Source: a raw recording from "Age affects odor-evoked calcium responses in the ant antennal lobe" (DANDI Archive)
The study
The authors image the antennal lobe of living clonal raider ants (Ooceraea biroi) during odour stimulation, to ask whether odour coding differs between young, nurse-like ants (about two weeks old) and older, forager-like ants (about two months old). Five general odorants and two alarm pheromones were given, at 3% or 48% in paraffin oil.

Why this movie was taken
It is one recording of many, not chosen for what it shows. A 20-day-old worker receives 48% ethanol, a general odorant, triggered from 2.4 to 7.4 s. GCaMP6s in Orco-positive olfactory sensory neurons reports calcium in their axons in the glomeruli. Two-photon, right antennal lobe; up is lateral, right anterior, but the picture may be rotated or mirrored. Top row: mean of 4 planes, 25-70 µm deep; bottom row: 85-130 µm. Left: fluorescence, contrast set per row. Right: dF/F against the first 3 volumes (dark grey none, brighter a rise, black a fall). 40 volumes, 1.21 s apart, 0 to 47.18 s; 0.385 µm pixels. Only 8 of 33 planes are used, so other glomeruli are missed. Planes are aligned in x and y only; depth shifts can cause flicker or mottling, and bleaching slow dimming.

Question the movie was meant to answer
Does calcium in the antennal lobe change around the ethanol stimulus, and if so where, when and in which direction?

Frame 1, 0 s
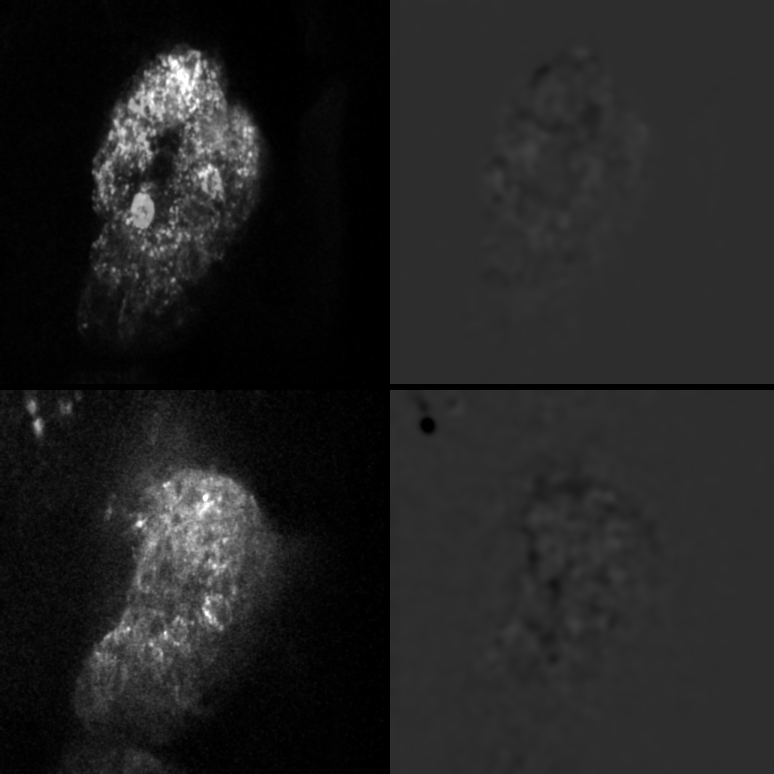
The antennal lobe is the ant's first olfactory relay, and here we see its input side: axons of Orco-positive sensory neurons whose cell bodies lie in the antenna. From work in insects generally, each neuron typically expresses one odorant receptor alongside the co-receptor Orco, and axons sharing a receptor converge on a glomerulus, where they contact projection neurons and local interneurons, both unlabelled here. Clonal raider ants have roughly 500 glomeruli. Odour binding opens receptor-Orco channels, spikes travel to the axon terminals, and calcium entering there brightens GCaMP6s. The coming ethanol pulse asks which terminals, if any, are recruited, and whether any fall below rest.

At present the axons are at rest, before odour. They fill the shallow lobe with punctate, varicosity-like fluorescence, and one compact, evenly bright rounded body and a second bright patch are probably individual glomeruli. The dark centre is probably neuropil or tract with few labelled axons. Deeper axons look more diffuse, partly from scattering. Resting brightness mixes axon density, GCaMP level and basal calcium, so it does not rank activity. The dF/F is nearly flat, as expected since this volume belongs to its own baseline; its faint mottling sets the noise floor. The one strong dark spot falls on an isolated bright body outside the lobe, probably because that body is moving, so it says nothing about glomerular input.

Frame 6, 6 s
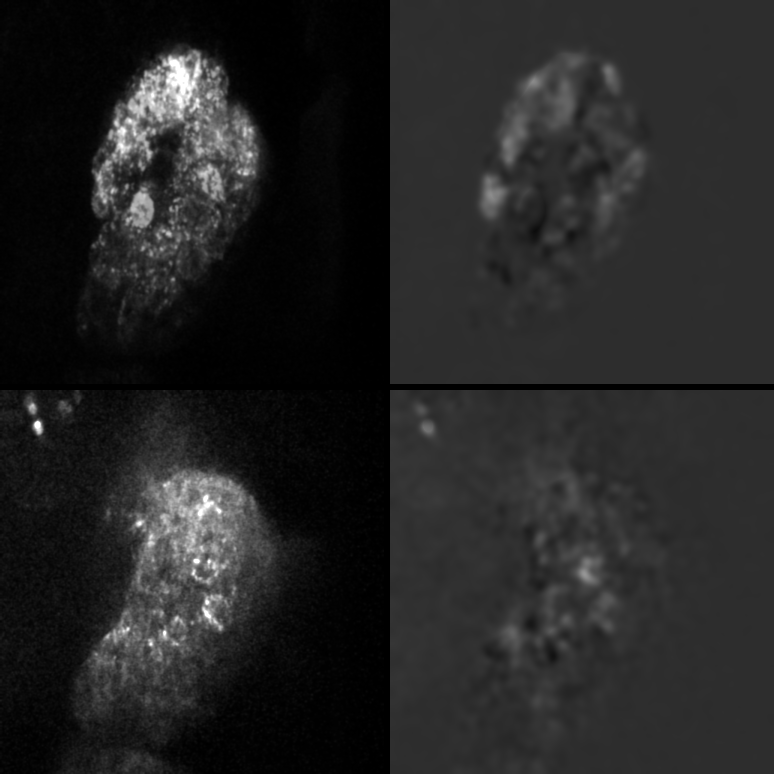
Ethanol is now recruiting a subset of sensory axons: calcium rises in discrete patches of the shallow lobe, as expected if only neurons with responsive receptors fire. The volume about 1.2 s after the trigger shows only fine mottling, probably slight movement. By about 4.8 s, coherent rises appear in a compact patch on one margin, across the end of the lobe nearest it, and more weakly along the opposite margin; they hold or strengthen by 6 s. The lag probably combines odour delivery with GCaMP6s kinetics.

The axons do not all rise at the same rate. The marginal patch is already about 50% above baseline in its first responding volume, whereas a small deep focus climbs from about 12% at 4.8 s to 50% at 6 s, so its neurons probably respond more slowly; 1.2 s sampling cannot resolve a finer order. Puncta at this focus outline a rounded shape, perhaps axon terminals in one glomerulus's outer shell. A depth shift could contribute, but these shallow and deep sites also rise in this ant's other ethanol trial and not in its alarm-pheromone trial, which favours an ethanol response.

The compact bright body shows no clear rise, so resting brightness did not predict recruitment. Dark flecks in the core resemble the earlier mottling and do not establish inhibition.

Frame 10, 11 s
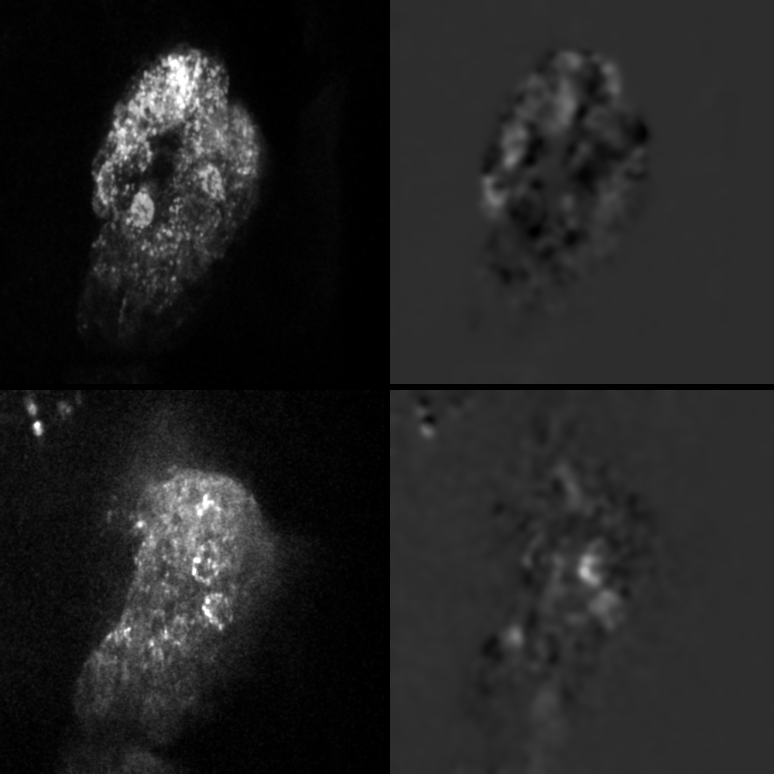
Calcium outlasts the ethanol pulse in some sensory axons and recedes in others, so the recruited terminals differ in how long they respond. In the deep lobe, the small focus strengthens into a crescent by about 7-8 s and is still bright at 11 s, nearly 4 s after the trigger ended; a weaker neighbouring patch also persists. Both lie on ring-like axon outlines, supporting terminals in the outer shells of two glomeruli. Lingering odour, continued receptor firing and slow GCaMP6s decay could all contribute.

In the shallow lobe, the marginal patch and the nearby end of the lobe stay raised but weaken and fragment, while the opposite margin fades more.

Falls below baseline deepen in the core, around the compact bright body and at a spot on the opposite margin. Presynaptic inhibition or reduced spontaneous firing is possible, but the isolated bodies outside the lobe now show paired rises and falls, and shallow outlines shift, so movement probably contributes to these falls and may also sharpen the crescent.

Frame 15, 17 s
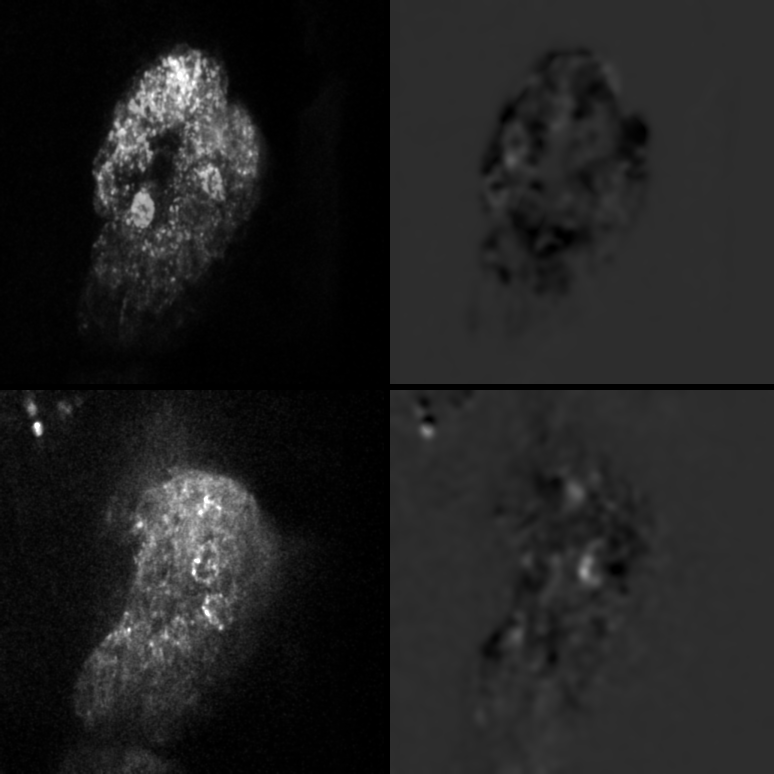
Calcium in the ethanol-recruited axons is returning toward rest, as expected once receptor drive ends and terminals pump or buffer calcium away. In the shallow lobe, the marginal patch and the nearby end of the lobe decline steadily through this interval and reach baseline at about 15 s, leaving only faint remnants at 17 s. In the deep lobe, the weaker patch beside the crescent fades over the same period.

The crescent outlasts them: its puncta are still about 60% above baseline at 17 s, almost 10 s after the pulse, too long for GCaMP6s decay alone. Its smooth decline from a peak near 8.5 s, and a similar though shorter rise at the same site in this ant's other ethanol trial, support prolonged calcium from sustained firing or lingering odour. In flies, too, sensory-axon calcium can outlast an odour (PMC5960692). A fall now flanks the crescent, so some displacement may lengthen its tail. A bright spot toward the lobe's end, weakly raised since about 5 s, sharpens beside another fall and is harder to attribute to firing. The bodies outside the lobe keep paired rises and falls.

Shallow falls remain on the opposite margin and shift beyond the compact body. Post-odour suppression is possible, but depth drift and bleaching could also produce them.

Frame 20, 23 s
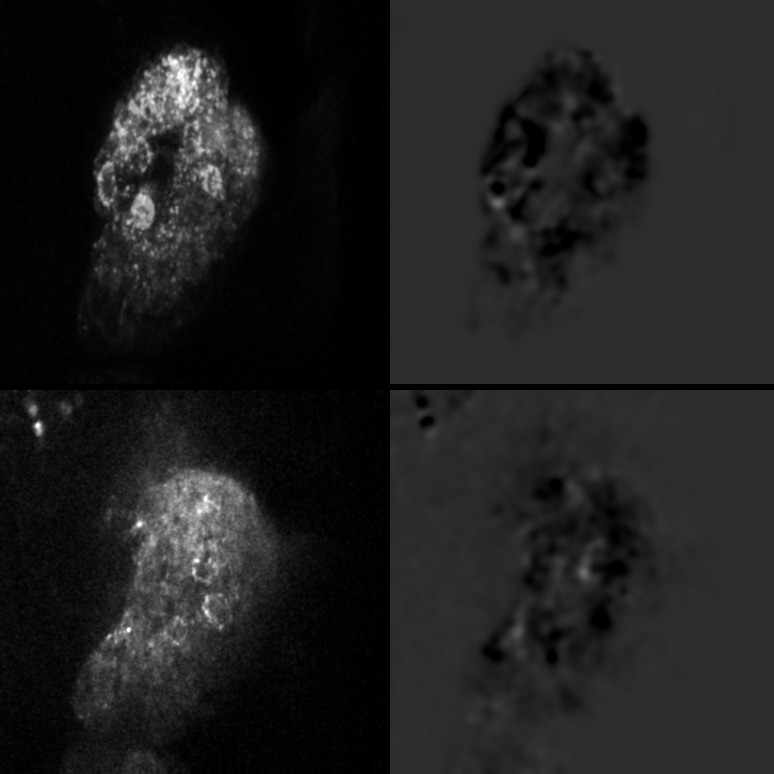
Ethanol-evoked calcium has nearly gone from the sensory axons, and no new recruitment is visible. In the shallow lobe, the marginal patch and nearby end show no coherent rise. In the deep lobe, the crescent's puncta keep dimming but remain about 30% above baseline at 23 s, nearly 16 s after the pulse. Lingering receptor firing could sustain them, although the steady dark partner suggests that displacement explains part of what remains. The weaker deep patch beside it has passed through baseline and now sits about 20% below.

Falls now dominate both depths as the whole lobe dims: mean shallow fluorescence drops from about 4% below baseline at 17 s to 13% below at 23 s, and the deep lobe follows. A smaller flicker rides on this trend, with shallow falls deepening at 21 and 23 s and easing at 22 s. By 23 s, two hollow outlines stand out beside the shallow core and at the recruited margin, and the marginal one has a dark interior with a brighter rim. This probably reflects a depth shift through glomeruli whose axons terminate mainly in the outer shell. The bodies outside the lobe also flip sign. So broad a decline fits bleaching or slow drift at least as well as post-odour suppression, even at the persistent fall on the opposite margin.

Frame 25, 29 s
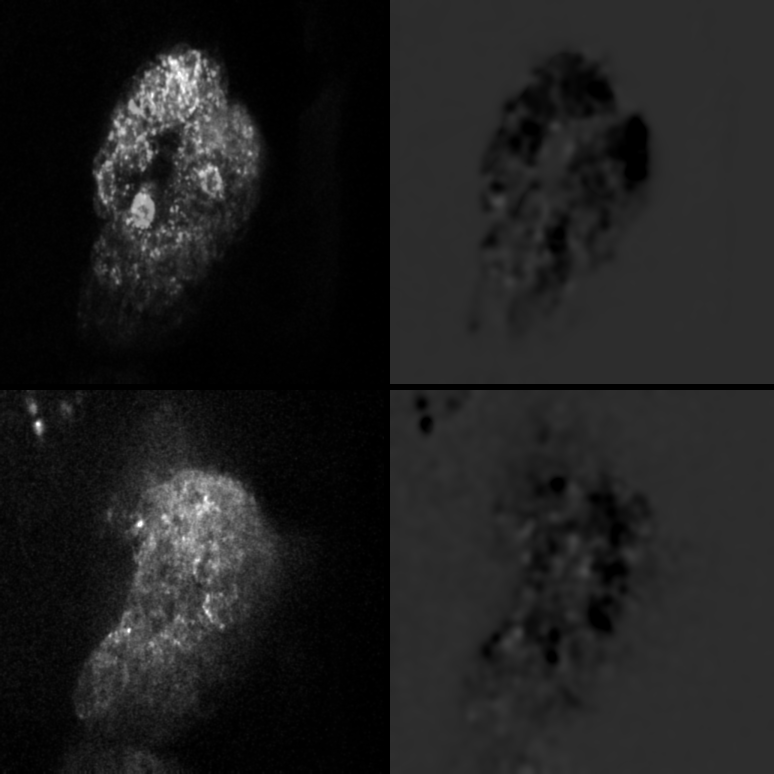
Sensory axons across much of the shallow lobe now sit below their pre-odour calcium signal, most deeply in one patch on the margin opposite the recruited one, and no new recruitment is visible. That patch has been falling since about 10 s; it is about 30% below baseline from 24 s and holds there to 29 s as the fall around it widens, while the hollow outlines beside the core ease. The lobe's bright end is about 15% below. The compact bright body has lost only about 9%, and the sparsely labelled core changes little on average.

The bodies outside the lobe turn from dark to bright by 24-25 s and back to dark at 29 s, yet the marginal fall barely follows them. It is therefore not explained by that back-and-forth movement alone. Reduced spontaneous firing or GABAergic presynaptic inhibition, known in flies (PMC4994068), is possible. However, the same margin darkens by a similar amount and on a similar schedule in this ant's alarm-pheromone trial, so the fall is not specific to ethanol. Bleaching, or slow depth drift that replaces these axons with dimmer tissue, is the simpler reading.

In the deep lobe, the crescent has almost gone and its ring outlines break up. Scattered falls remain beside it, consistent with a residual depth shift.

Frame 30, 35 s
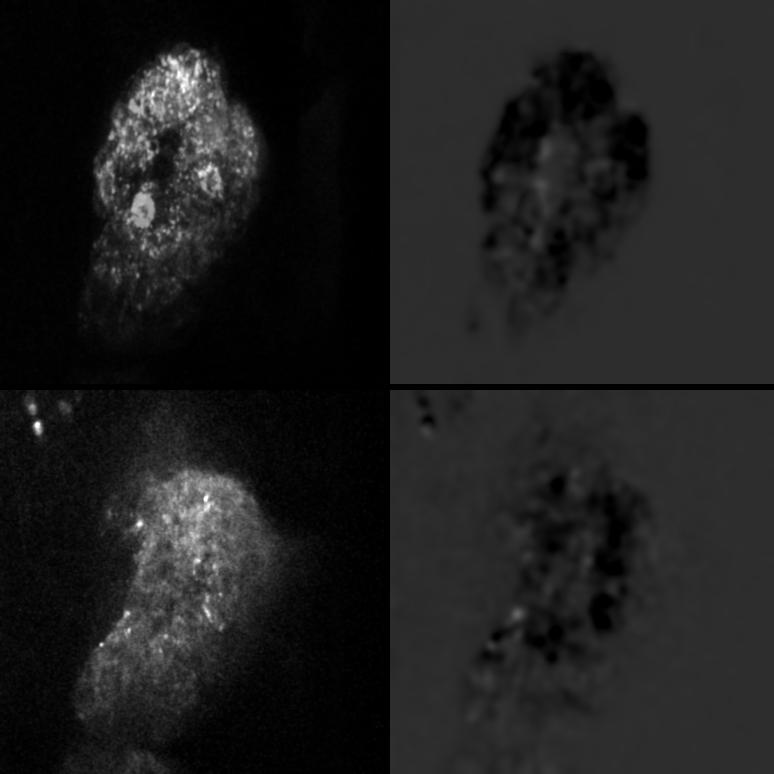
Sensory axons show no new ethanol response, and the lobe-wide dimming has nearly levelled: mean shallow fluorescence stays about 15-18% below its pre-odour level from 29 to 35 s. The fall on the opposite margin holds near 25-30%, and the bright end loses only a little more. The clearest further loss is in the marginal patch that ethanol recruited, which goes from about 6% below baseline at 29 s to about 25% below at 35 s. The ring of axons there narrows over the same seconds, so slow depth drift probably contributes. The compact bright body still falls little, so uniform bleaching alone fits poorly; uneven bleaching or reduced spontaneous firing could add to the drift.

A band of falls beyond the compact body peaks at 30-31 s and partly eases, more like movement than inhibition. By 34-35 s, thin rises line the core, where sparse labelling makes dF/F sensitive to small shifts.

In the deep lobe, falls persist along one flank. A small rise beside a fall near the opposite edge at 35 s probably reflects displacement, since the bodies outside the lobe also keep changing sign.

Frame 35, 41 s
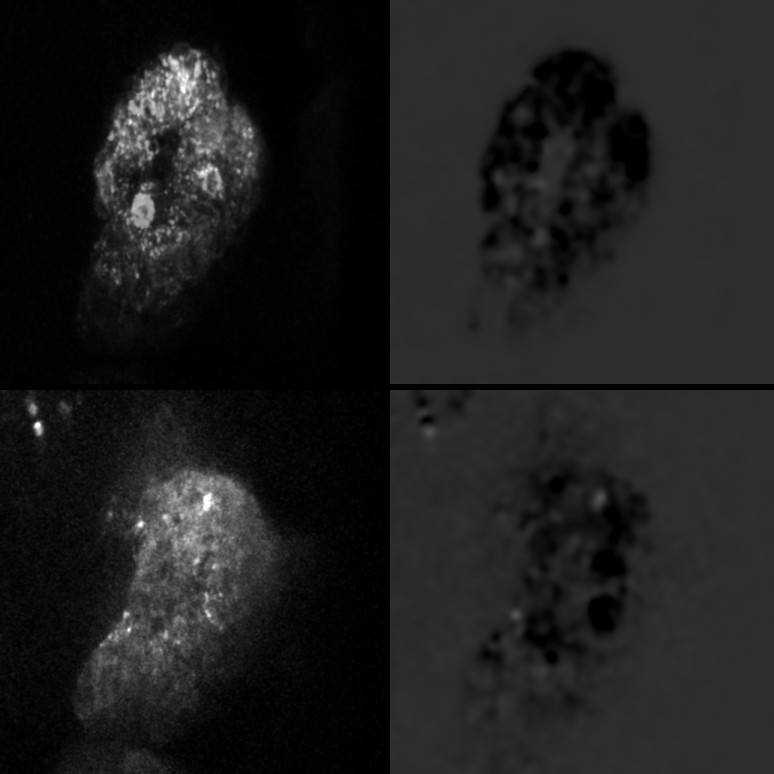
Sensory axons on one flank of the deep lobe now show their signal deficit mainly in two rounded patches, while no sustained new recruitment follows the ethanol. The larger patch occupies the glomerulus-like ring beside the crescent that brightened weakly after the pulse. It has been dark since the mid-20s of seconds and now sits about 25-33% below baseline, against a curved row of bright axon puncta. The smaller one lies next to the former crescent. That containment would fit less spontaneous firing or presynaptic inhibition of a single receptor class. However, a slow depth drift moving the plane out of a glomerulus's bright shell would look the same, and the ring itself has become dim and incomplete.

At 41 s a punctum near the lobe's end brightens abruptly, and nearby falls ease. A spontaneous axonal calcium event is possible, but it lasts only one volume so far. The shallow core's thin rises fade and the opposite margin breaks up in that same volume, so a depth shift is more likely.

In the shallow lobe, the recruited marginal patch, the opposite margin and the bright end stay roughly 20-30% below baseline, with no sign of recovery over 30 s after the pulse.

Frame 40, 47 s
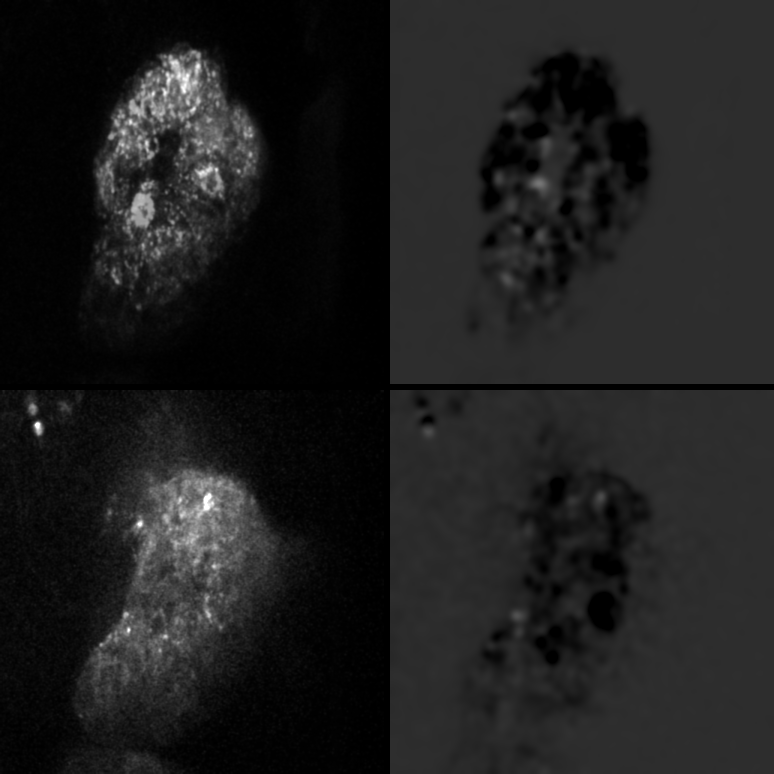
Sensory axons in several glomerular regions stay below their pre-odour signal to the end, nearly 40 s after the ethanol pulse, with no convincing new response. Mean fluorescence ends about 19% down in the shallow lobe and 15% down in the deep lobe. The larger rounded deficit in the deep lobe, about a third below baseline, holds its place and shape in every volume, while smaller falls elsewhere vary from volume to volume. That contrast suggests a lasting local change overlaid by movement, but less spontaneous firing, presynaptic inhibition and slow depth drift remain indistinguishable at that one site. The general decline is not specific to ethanol: this ant's alarm-pheromone trial ends about 20% down at both depths.

The punctum near the lobe's end stays weakly raised through 47 s; such a step-like, lasting change fits displacement of a bright varicosity better than a spontaneous calcium event. In the shallow lobe, small rises beside the core and beyond the compact body grow from about 45 s and are strongest at 47 s as axon texture changes, and the recruited marginal ring has lost its earlier outline, probably through a depth shift.

Overall, the best-supported ethanol response is the early, patchy, transient calcium rise, in the shallow margins and nearby end and in the deep crescent with its neighbour. The late falls do not establish odour-evoked inhibition.

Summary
Orco-positive sensory neurons carry odour signals from the antenna to terminals in the antennal lobe's glomeruli. Each glomerulus typically pools axons sharing one receptor, and calcium entering the terminals brightens GCaMP6s. At 0 s the axons rested near baseline. About 1.2 s after the 2.4 s ethanol trigger there was no coherent change. By about 4.8 s, calcium rose in discrete parts of the shallow lobe: along the margins, by about 50% in the strongest patch, and at one end. A deep crescent rose more slowly, roughly doubling by 8.5 s, with a weaker neighbouring patch; both lie on ring-like axon outlines. The shallow rises began to wane as the pulse ended and reached baseline by about 15 s, as did the deep patch, while the crescent decayed over some 20 s. Meanwhile the whole lobe dimmed: falls spread from about 12 s, mostly developed by 25 s, and then stayed nearly level to 47 s at about 15-19% below baseline. Changing axon outlines and sign-flipping bodies outside the lobe indicate movement as well, so the transient rises and the late decline need different levels of confidence.

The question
Yes for the rises. Calcium increases in a subset of axons, starting 1.2-2.4 s after the trigger and declining from about its end in the shallow lobe. The same shallow and deep sites, including the crescent, rise in this ant's other ethanol trial, and none does in its alarm-pheromone trial, so these are probably ethanol responses. Only the crescent's long tail remains partly open to displacement. Two other young ants given ethanol show little comparable rise in these planes, so the size of the response is not general.

For the falls, no ethanol-evoked decrease is established. Declines of about 12-23% develop in all four comparison recordings, including the alarm-pheromone trial, so bleaching and depth drift probably explain most of the dimming. Local inhibition cannot be excluded. With no solvent control and only 8 of 33 planes, silent and missed glomeruli remain unresolved.

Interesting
1. The deep patch beside the crescent is raised at 11 s, but the same ring-outlined glomerulus is a solid deficit at 47 s, about a third below baseline. A receptor class may fire and then be suppressed, or its bright shell may have left the plane. The same site ends only about 18-20% down in the other ethanol trial and in the alarm trial, where it did not first rise. Confidence in the reversal is fairly high, in suppression low. Volumetric registration with a calcium-independent marker, repeated ethanol and solvent trials, and GABA-receptor block would test it.

2. Some glomeruli look hollow at 8-11 and 23 s, while the compact bright body stays evenly filled. Sensory axons may innervate shells in some glomeruli and whole volumes in others; in honeybees, axons from basiconic sensilla stay mainly in the outer regions of glomeruli (PMC4148592). Confidence is moderate, since optical sections can mislead. High-resolution stacks with a synaptic counterstain would show it.

3. The compact bright body shows no rise; it dips about 10-13% around 11-13 s, as it also does in the other ethanol trial and the alarm trial, so the dip is not ethanol-specific. Its receptor may not detect ethanol, or high resting calcium may limit further brightening. Confidence in no large response is fairly high. An odour panel, plus depolarisation to measure GCaMP's remaining range, would distinguish these.

